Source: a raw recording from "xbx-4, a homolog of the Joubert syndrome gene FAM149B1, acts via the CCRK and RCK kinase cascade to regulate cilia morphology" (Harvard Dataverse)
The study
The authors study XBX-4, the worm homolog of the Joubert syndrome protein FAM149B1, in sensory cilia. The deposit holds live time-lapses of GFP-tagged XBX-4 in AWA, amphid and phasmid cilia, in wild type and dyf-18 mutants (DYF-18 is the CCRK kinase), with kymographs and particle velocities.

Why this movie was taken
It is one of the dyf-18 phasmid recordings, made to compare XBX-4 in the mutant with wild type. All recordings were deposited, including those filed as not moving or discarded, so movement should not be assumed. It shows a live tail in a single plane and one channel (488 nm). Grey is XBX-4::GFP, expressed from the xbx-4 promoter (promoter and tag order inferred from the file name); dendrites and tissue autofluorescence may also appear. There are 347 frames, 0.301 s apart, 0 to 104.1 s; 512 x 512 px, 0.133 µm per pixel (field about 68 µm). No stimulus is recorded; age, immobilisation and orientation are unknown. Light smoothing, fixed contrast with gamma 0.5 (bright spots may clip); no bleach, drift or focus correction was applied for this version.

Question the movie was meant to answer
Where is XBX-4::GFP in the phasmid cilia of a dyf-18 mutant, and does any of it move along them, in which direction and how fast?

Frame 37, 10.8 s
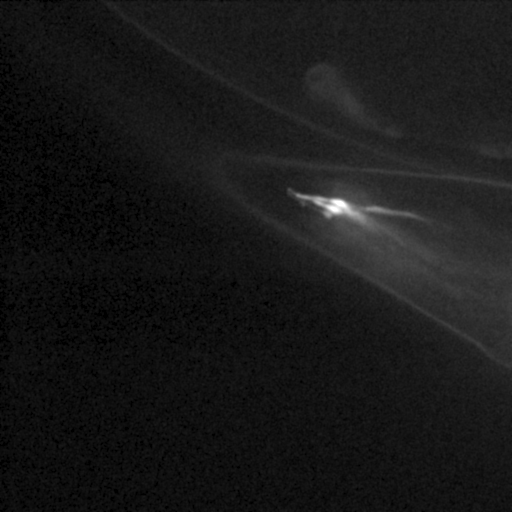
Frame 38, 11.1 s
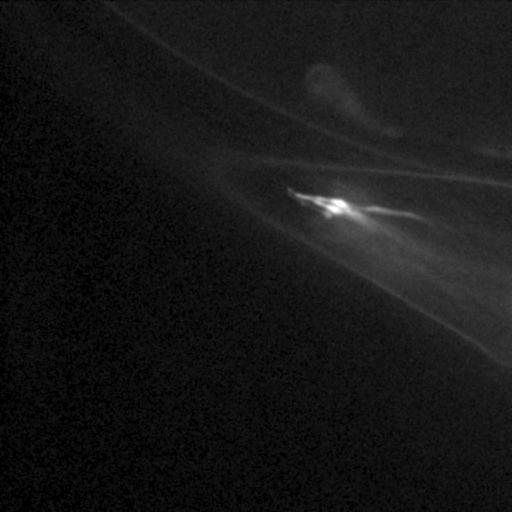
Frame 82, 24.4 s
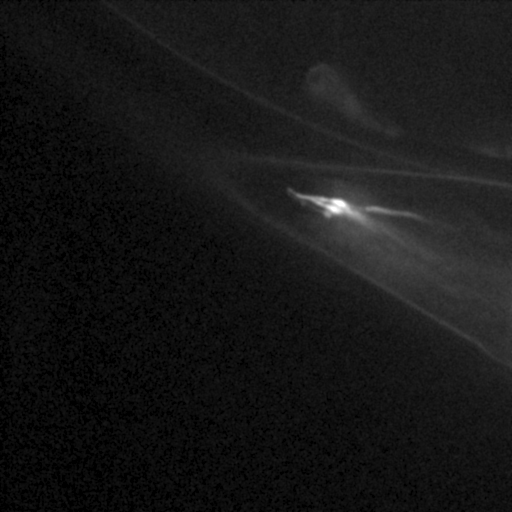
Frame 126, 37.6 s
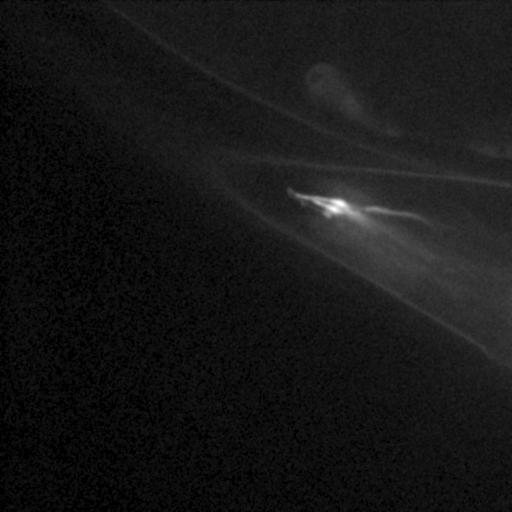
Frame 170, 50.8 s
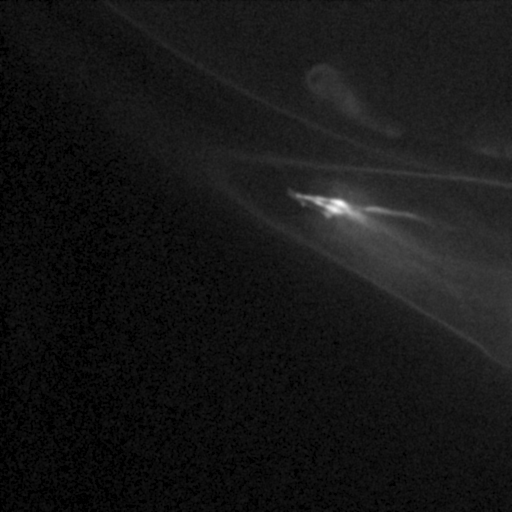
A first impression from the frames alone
XBX-4::GFP moves toward the tip in slow, faint patches well below canonical IFT speed. Tracked in the notes: loads 10-20% above the standing pool advance at about 0.13-0.28 µm/s within 3.5 µm of the base and 0.3-0.4 µm/s beyond, past landmarks that stay fixed. Established: wild-type IFT runs at about 0.7 µm/s in the middle segment and faster distally. Inference: XBX-4 could ride trains slowed by loss of DYF-18, could detach and rebind often so its density peak lags the trains, or could use slow motors regardless of genotype. The broad, weak patches could also be travelling density fluctuations rather than single trains. No usable wild-type speed is available here, so the mutant effect is open.

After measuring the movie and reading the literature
XBX-4 creeps slowly tipward in mutant tail cilia
In a tail sensory cilium of a worm lacking the kinase DYF-18, a tagged Joubert-syndrome protein homolog travels toward the tip in faint patches at about 0.2-0.4 micrometres per second; the two wild-type cilia that could be measured reliably show about 0.5, but there are too few animals to say that the mutation causes the difference.

What is missing comes first: no IFT marker was imaged, temperature and session are unknown, and about three mutant and two wild-type animals cannot carry a genotype test. The cause of the slow movement is therefore untested.

The movement itself is real. In one of the two cilia of this dyf-18 tail, faint XBX-4::GFP patches leave the edge of the basal bulb and travel to the tip. The best speed is 0.30 um/s, 0.22 near the base and 0.40 further out, with forward power 2.5 times the shuffled null. Four traced patches show the same acceleration. The second cilium agrees weakly and overlaps the first, so it adds little. Patches are 5-13% above the pool.

Raw-data handling does not produce this. The movie is a single plane without projection; unregistered frames agree, a static model cilium with the measured jitter, bleaching and noise does not show it, and a neighbouring process is still. Synthetic trains are recovered. Fast trains of 5% amplitude are excluded; trains of 2% are not.

Tipward movement also appears in 5 of 5 other movies, wild type included. At matched distances from the bulb, 5 of 7 dyf-18 recordings give 0.13-0.30 um/s, a sixth 0.47 and a seventh no stable value; two of these movies look like the same worm. The 2 of 4 wild-type cilia with stable values give 0.46-0.50. So reliable wild-type cilia are faster, by a little under twofold. Against this, the two other wild-type cilia gave unstable values that overlap the mutant, single traces overlap, and the Fourier measure does not separate one wild-type cilium from the mutant. I treat a genotype effect as suggestive.

Wild-type XBX-4 is also below the textbook IFT speed of 0.7 um/s, so part of the slowness needs no mutation. The leading, untested explanation is that XBX-4 rides trains with kinesin-2 motors slowed by loss of the DYF-18 to DYF-5 cascade. The nearest paper opened restates that dyf-5 loss changes kinesin coordination and cites a 2007 title on reduced motor speed; DYF-18 acts upstream of DYF-5. Single motors in wild-type phasmid cilia also start slowly and accelerate. Frequent detachment from trains remains open.

The record says the authors measured particle velocities for this comparison; the paper could not be read. What might be new is only XBX-4 and dyf-18 as a further case of a known effect. The decisive test is XBX-4 with a second-colour IFT protein in both genotypes, same day and temperature, scored blind.

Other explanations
1. Animal, temperature, session or measurement differences rather than genotype: about 25%. For: about 3 vs 2 animals, overlap in weaker cilia. Against: all clear mutant cilia are slower than both reliable wild-type cilia.
2. Intermittent attachment to trains, so patches lag them, in either genotype: about 20%. For: wild-type XBX-4 is also slow; kinesin-II switching lowers its apparent speed. Not testable without an IFT marker.
3. Foreshortening by tilt: about 5%. Against: halving speed needs about 60 degrees, yet width stays 0.53-0.57 um at 6-8 um along the upper cilium. Near the bulb width is inflated by the neighbour, so tilt there is less constrained.
4. Many faint fast trains blending into slow patches: about 3%. Trains of 5% are excluded in the upper cilium, 2% are not.
5. Jitter, registration or bleaching: under 2% for the upper cilium.

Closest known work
Nearest opened: PMC4171540 restates that dyf-5 loss uncouples the kinesins so that IFT travels with kinesin-II, and cites PMC1855366 (Burghoorn 2007, not opened) by title: DYF-5 mutation 'reduces their speed'. Same: loss in this kinase cascade slows anterograde motors. Differs: dyf-5, motors. Left as new, if not in the source paper: XBX-4 as the moving protein and dyf-18 as the mutant.
PMC11043347 (opened): wild-type phasmid cilia; kinesin-II rises from about 0.1 to 0.35 um/s across the transition zone, faster after about 1 um; apparent speed differs between train components. Same: slow start, acceleration. Differs: wild type, not XBX-4, shorter slow zone.
PMC8692433 (source, not readable): same protein and genotypes, velocities quantified per the record, values unknown.
PMC9391949 (opened): DYF-18 upstream of DYF-5, XBX-4 regulates DYF-18; no XBX-4 speeds in the passages shown.
PMC13126320 (opened): xbx-4 behaviour; no speeds in the passages shown.
PMC12237634 (opened): cites Mul 2025, DYF-5 affects train turnaround.
PMC12086560, PMC9407615, PMC12020746: tried, not readable.

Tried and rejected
Rejected: drift or registration, and jitter plus bleach plus noise; trains of 5% or more at 0.8 um/s.
Raw-data handling: single plane, no projection. 168 and 167 average 3 raw frames (0.3 s), in which 0.4 um/s moves 0.12 um, too little to make slow tracks. Kymographs average 4 px across the cilium. Windows exclude focus steps and were chosen by eye. Display gamma was inverted and 8-bit clipping lies in the bulb. These could hide faint fast trains but the static-cilium control does not yield the tracks.
Measurements against a genotype difference:
- Wild-type 207 left: 0.9-1.1 um/s over its full length but medians 0.25-0.28 at matched positions, range 0.10-1.54. Wild-type 196 lower: medians 0.44 and 0.28; second window below null. Both set aside as processing-dependent; if kept, they overlap the mutant.
- 167 first cilium (dyf-18): 0.44-0.47, as fast as wild type, with reverse power 0.243 exceeding forward 0.195.
- 168: nothing above null in the first cilium at 0-25 s, unstable later (0.22-0.74); second cilium no asymmetry at 0-25 s (0.02).
- Fourier fan analysis is broad: 196 upper peaks in the same 0.2-0.5 um/s bins as the mutant (0.51, 0.62), so it does not separate them.
- Single-track tracing: the one wild-type 196 track gives 0.32 and 207 right 0.35-0.50, against mutant 0.23-0.38 and 0.15-0.33; these overlap.
- Reverse power also exceeds the null in several wild-type windows (196 upper 0.132 vs 0.068), jitter or retrograde movement, not resolved.

